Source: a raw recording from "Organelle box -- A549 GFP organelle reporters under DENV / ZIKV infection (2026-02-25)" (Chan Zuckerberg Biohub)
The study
Live A549 human lung adenocarcinoma cells, each well carrying one GFP-tagged organelle marker (five markers in all), were imaged in 3D every 6 h on a spinning-disk confocal in two uninfected wells, a Dengue-virus well and a Zika-virus well.

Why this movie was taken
It is one of 9 fields from the Zika well D2 with this marker, in a collection for comparing organelles across conditions; it was not chosen for what it shows. Left: GFP-tagged MAP1LC3B, a marker for autophagosomes, as a maximum projection that may not span the full cell depth (gamma 0.7; brightest parts can saturate). Right: label-free phase, one plane, reconstructed from brightfield. Both panels show the same field; 0.352 µm per pixel. There are only 4 frames, at 0, 6, 12 and 18 h after the first; virus was added a few hours before filming, dose not given. No channel reports which cells are infected. Cells can move, divide or detach unseen between frames. Bleaching, drift and focus are uncorrected. Fields of one well may overlap and are not independent replicates.

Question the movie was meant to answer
In a well given Zika virus, do the distribution and brightness of GFP-MAP1LC3B, and the cells' shape and number, change over 18 h or stay the same?

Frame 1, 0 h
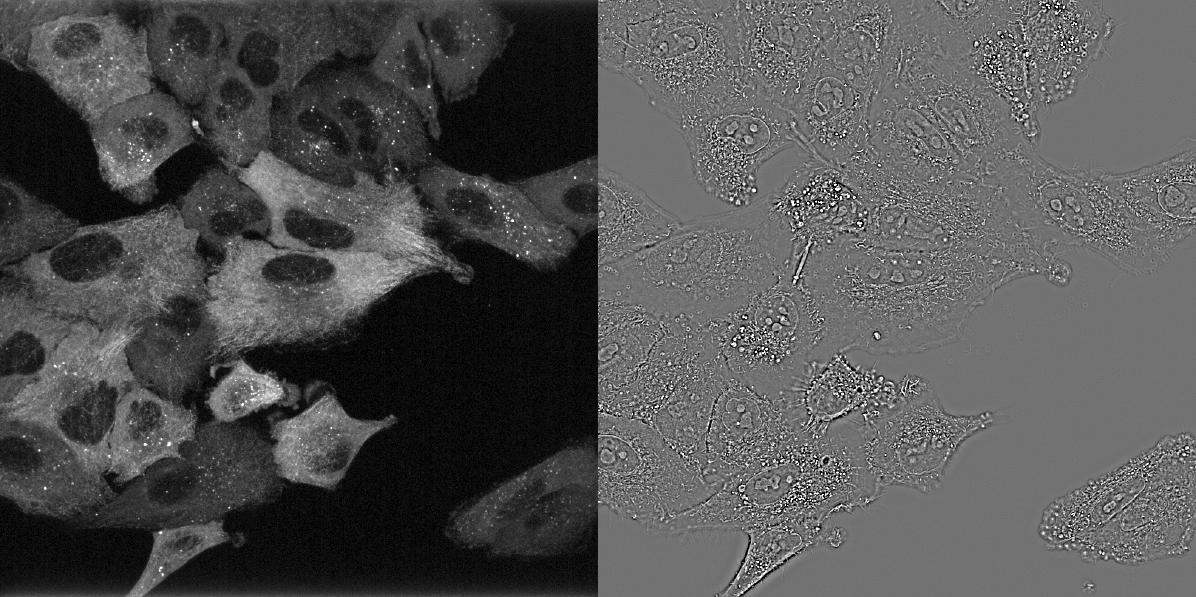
These A549 lung carcinoma cells carry GFP-MAP1LC3B (LC3), which reports where autophagy membranes form. Soluble LC3-I fills the cytoplasm. When autophagy is engaged, some LC3 is coupled to phosphatidylethanolamine as LC3-II on growing autophagosomes, which appear as puncta, then fuse with lysosomes and are degraded. Punctum number therefore reflects formation balanced against clearance, and cannot separate the two. In other cells, Zika replicates on remodelled ER and can both induce autophagy and blunt ER-phagy; the series asks whether LC3 and cell survival change here.

A few hours after virus addition, most cells keep LC3 mainly diffuse and largely outside the nucleus, with modest puncta, suggesting basal autophagy. The load is uneven: some cells cluster bright puncta beside the nucleus, where autophagosomes and lysosomes commonly gather, while neighbours have few. The brightest spread cells show fine LC3 fibres toward their edges, probably reflecting LC3's known microtubule binding. Their overall brightness more likely reflects reporter expression than autophagic activity.

Most cells are flat and adherent, with intact nuclei and clear nucleoli in phase, forming a patchy sheet with open space. A few are contracted or packed with granules, but without an infection marker or uninfected comparison, this cannot be attributed to Zika.

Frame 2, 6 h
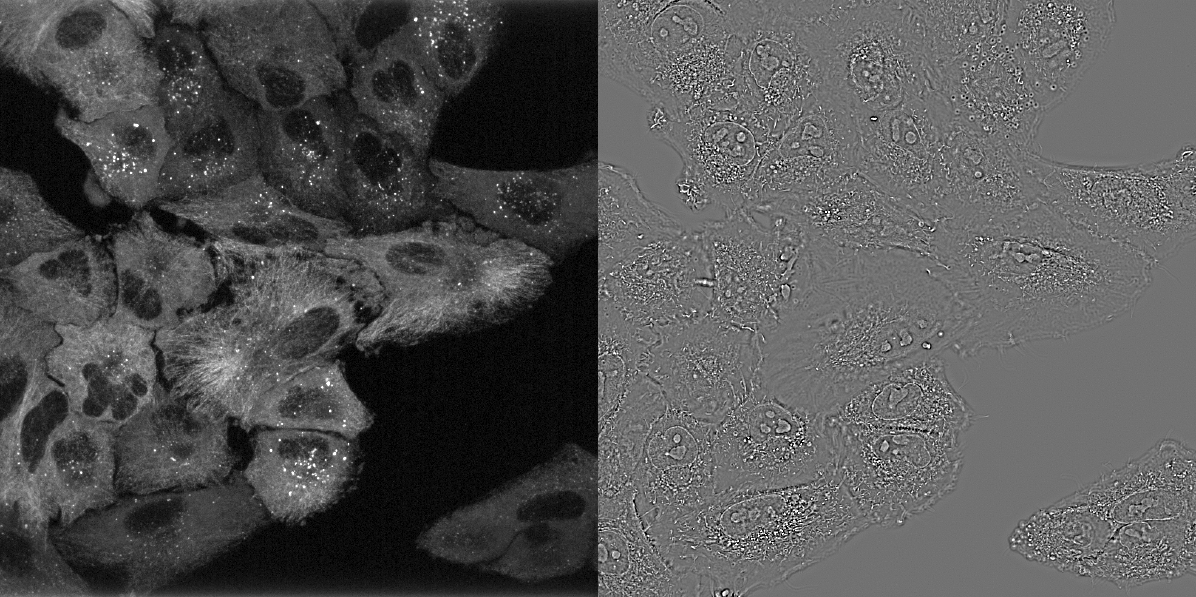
Several cells now hold more LC3 in larger, brighter puncta, mostly beside the nucleus. This is clearest in the upper cluster and in one of two neighbouring cells at the gap edge. More autophagosomes are probably forming, being cleared more slowly, or clustering near lysosomes. Because acid quenches GFP, the bright puncta are probably mostly not yet fused or are poorly acidified. Zika could cause this, but so could nutrient depletion or crowding.

The response is uneven: the isolated pair and the brightest spread cells still have few puncta. In those bright cells LC3 fibres are sharper, and in one they radiate from a focus away from the nucleus, supporting the microtubule reading, though focus may contribute.

The cells also rearranged, the two bright ones shifting apart along the gap. The small contracted cells are gone as such; two flatter cells now sit nearby, probably the same ones respread. Nuclei and nucleoli look intact, with no clear cell loss.

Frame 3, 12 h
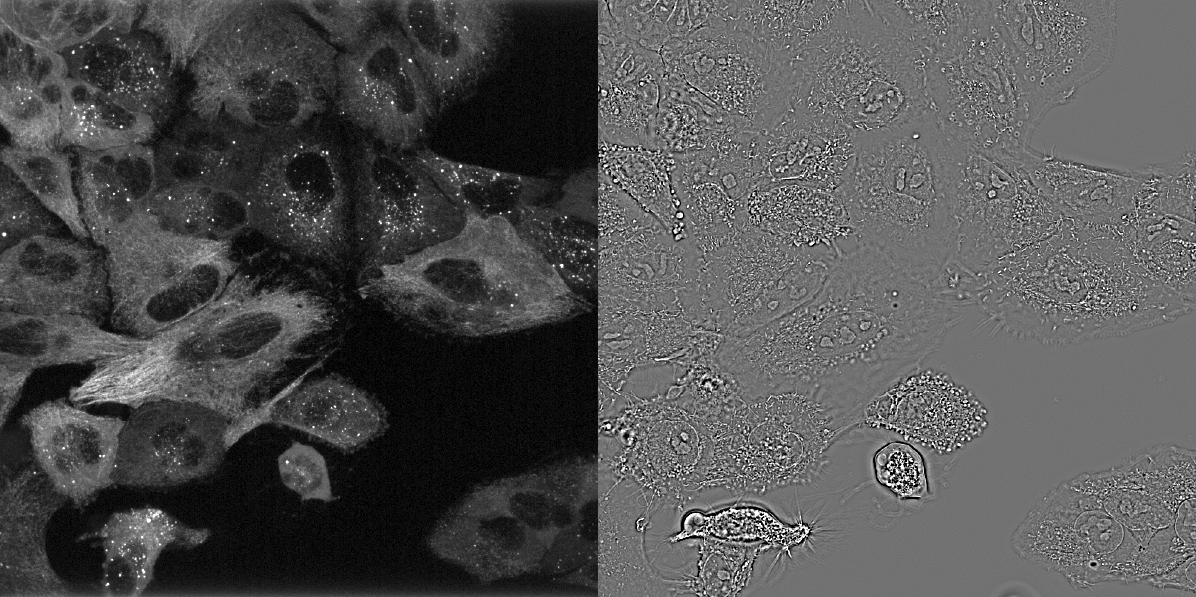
The sheet is loosening along its lower edge while LC3 puncta rise little further. The lower cells have pulled apart, leaving wide gaps and a thin tether. Two cells there have contracted: one is small and compact; the other is narrow and shrunken, with retraction fibres, a bleb-like bulge and crowded LC3 puncta, and lies against a flatter cell whose own puncta surround its nucleus. A third cell at the gap edge stays spread but is packed with granules. Adhesion loss probably drives the contraction, through early death, migration or division; Zika cytopathic effect is possible, but infection is unmarked. Both contracted cells still hold LC3, arguing against gross membrane rupture.

Upper cells keep perinuclear puncta at about their 6 h density, near 12 per 1000 µm² of cell area, while the diffuse LC3 between them has dimmed by about 14%. Formation and clearance may be near balance over a shrinking soluble pool, although extensive rearrangement prevents matching most cells. The isolated pair remains punctum-poor, so contraction and high LC3 are not general responses across the field.

The brightest fibrous cell has drawn its LC3 fibres into parallel bundles toward a tapered end, consistent with microtubules realigning as it elongates. Cells have also closed the upper-left gap, so motility persists.

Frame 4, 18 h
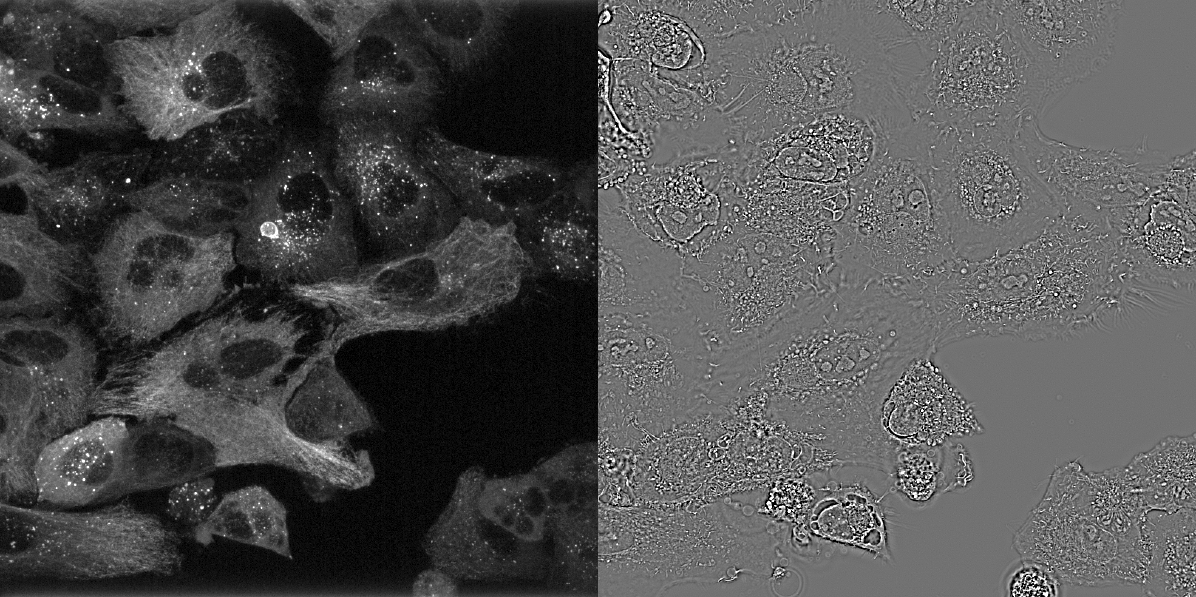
Cell damage now reaches beyond the lower edge, although most of the sheet stays adherent. Phase shows three small, rounded, granular bodies, probably dying cells or their remnants. One, near the compact cell's former position, has almost no LC3 of its own, so if it is that cell, its membrane has probably since failed. Another keeps bright puncta. An angular cell beside it holds large vacuoles around its nucleus, so it looks stressed rather than recovered. Several upper and right-edge cells have sharply outlined, often indented nuclei pressed by a rounded granular zone. In other human cells Zika gathers remodelled ER into such a compartment beside the nucleus [PMC13517270] and can cause ER-derived vacuoles [PMC6971992]; this may be the same, but nothing here marks virus or ER.

LC3 load is diverging between neighbours: in the lower pair one cell has gained larger, brighter puncta while the other keeps few, and the granular triangular cell has lost most of its own. Local formation or clearance probably differs. A new LC3-rimmed body about 6 µm wide, beside a punctate cell's nucleus, is too large for a typical autophagosome; it may be an LC3-coated vacuole around engulfed debris, or an overlying cell fragment, since LC3 also fills its interior.

The bright cell has extended a fibre-filled arm around the triangular cell, so healthy-looking cells still migrate.

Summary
These A549 cells balance autophagosome formation against lysosomal clearance. GFP-LC3 shows the outcome as puncta over a diffuse soluble pool, so it reads load rather than flux. At 0 h most cells carried modest, uneven puncta, consistent with basal autophagy. By 6 h several cells, especially in the upper cluster, held larger, brighter puncta beside their nuclei, so formation had probably risen or clearance slowed. At 12 h the upper cells kept that punctum density while their diffuse LC3 dimmed. By 18 h the diffuse pool was dimmer still and neighbours differed strongly: one lower cell was loaded while its partner had few.

The cells stayed motile throughout, shifting along the gap and closing the upper-left space by 12 h. The brightest cells kept LC3 fibres, probably microtubule-bound, which were bundled in an elongated cell at 12 h. Along the lower edge, cells separated and two contracted at 12 h. At 18 h there were three rounded granular bodies, probably dying cells or remnants, a vacuolated cell, and upper and right-edge cells with granular zones pressed against sharply outlined nuclei, while most of the sheet stayed spread.

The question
Yes in part: LC3 distribution and brightness both change over 18 h. Punctum density rises about 1.4-fold, from 8 to 12 per 1000 µm² of cell area, with most of the rise by 6 h, while median diffuse LC3 falls by about a quarter. Two other Zika fields changed the same way (puncta up about 1.3-fold, diffuse LC3 down 15–27%). Three uninfected fields did not: puncta held or fell, and diffuse LC3 moved between a 5% gain and an 11% loss. Bleaching alone therefore explains the dimming poorly. Crowding is also a weak explanation, since cell-covered area grew 24–51% in those uninfected fields and 12% here. Shape changes include contraction, rounding, vacuoles and granular juxtanuclear zones in a minority of cells; the uninfected fields at 18 h lacked comparable vacuolated cells. Cell number shows no obvious collapse, but migration and unseen division or detachment prevent a firm count. The pattern fits an effect of Zika, which raises LC3 puncta in endothelial cells [PMC5977252], but all Zika fields come from one well, may overlap, and carry no infection marker, so the cause is not shown.

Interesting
1. At 18 h an LC3-rimmed body about 6 µm wide sits beside a punctate cell's nucleus. It could be LC3 conjugated to a single-membrane vacuole around engulfed debris, or an overlying fragment, since its interior also holds LC3 signal. Confidence is low on its identity. Z-stacks, LAMP1 staining and ATG16L1 WD40-domain mutants that block this conjugation [PMC5813257] would test it.

2. The brightest cells show LC3 fibres but few puncta. Microtubule binding of abundant LC3 is likely (moderate confidence), and the bright background may hide puncta. Similar fibres appear in uninfected cells, so they need no virus. Tubulin co-imaging, nocodazole and lipidation-deficient LC3 G120A would separate these.

3. At 18 h several cells have a rounded granular zone indenting a sharply outlined nucleus. It may be a Zika replication compartment of remodelled ER, or a stress response (moderate confidence in the shape, low in the cause). Viral NS3 or double-stranded RNA staining with an ER marker would test it. Lobed or apparently multiple nuclei, by contrast, also occur in uninfected wells and at 0 h, so they are probably a feature of this line.

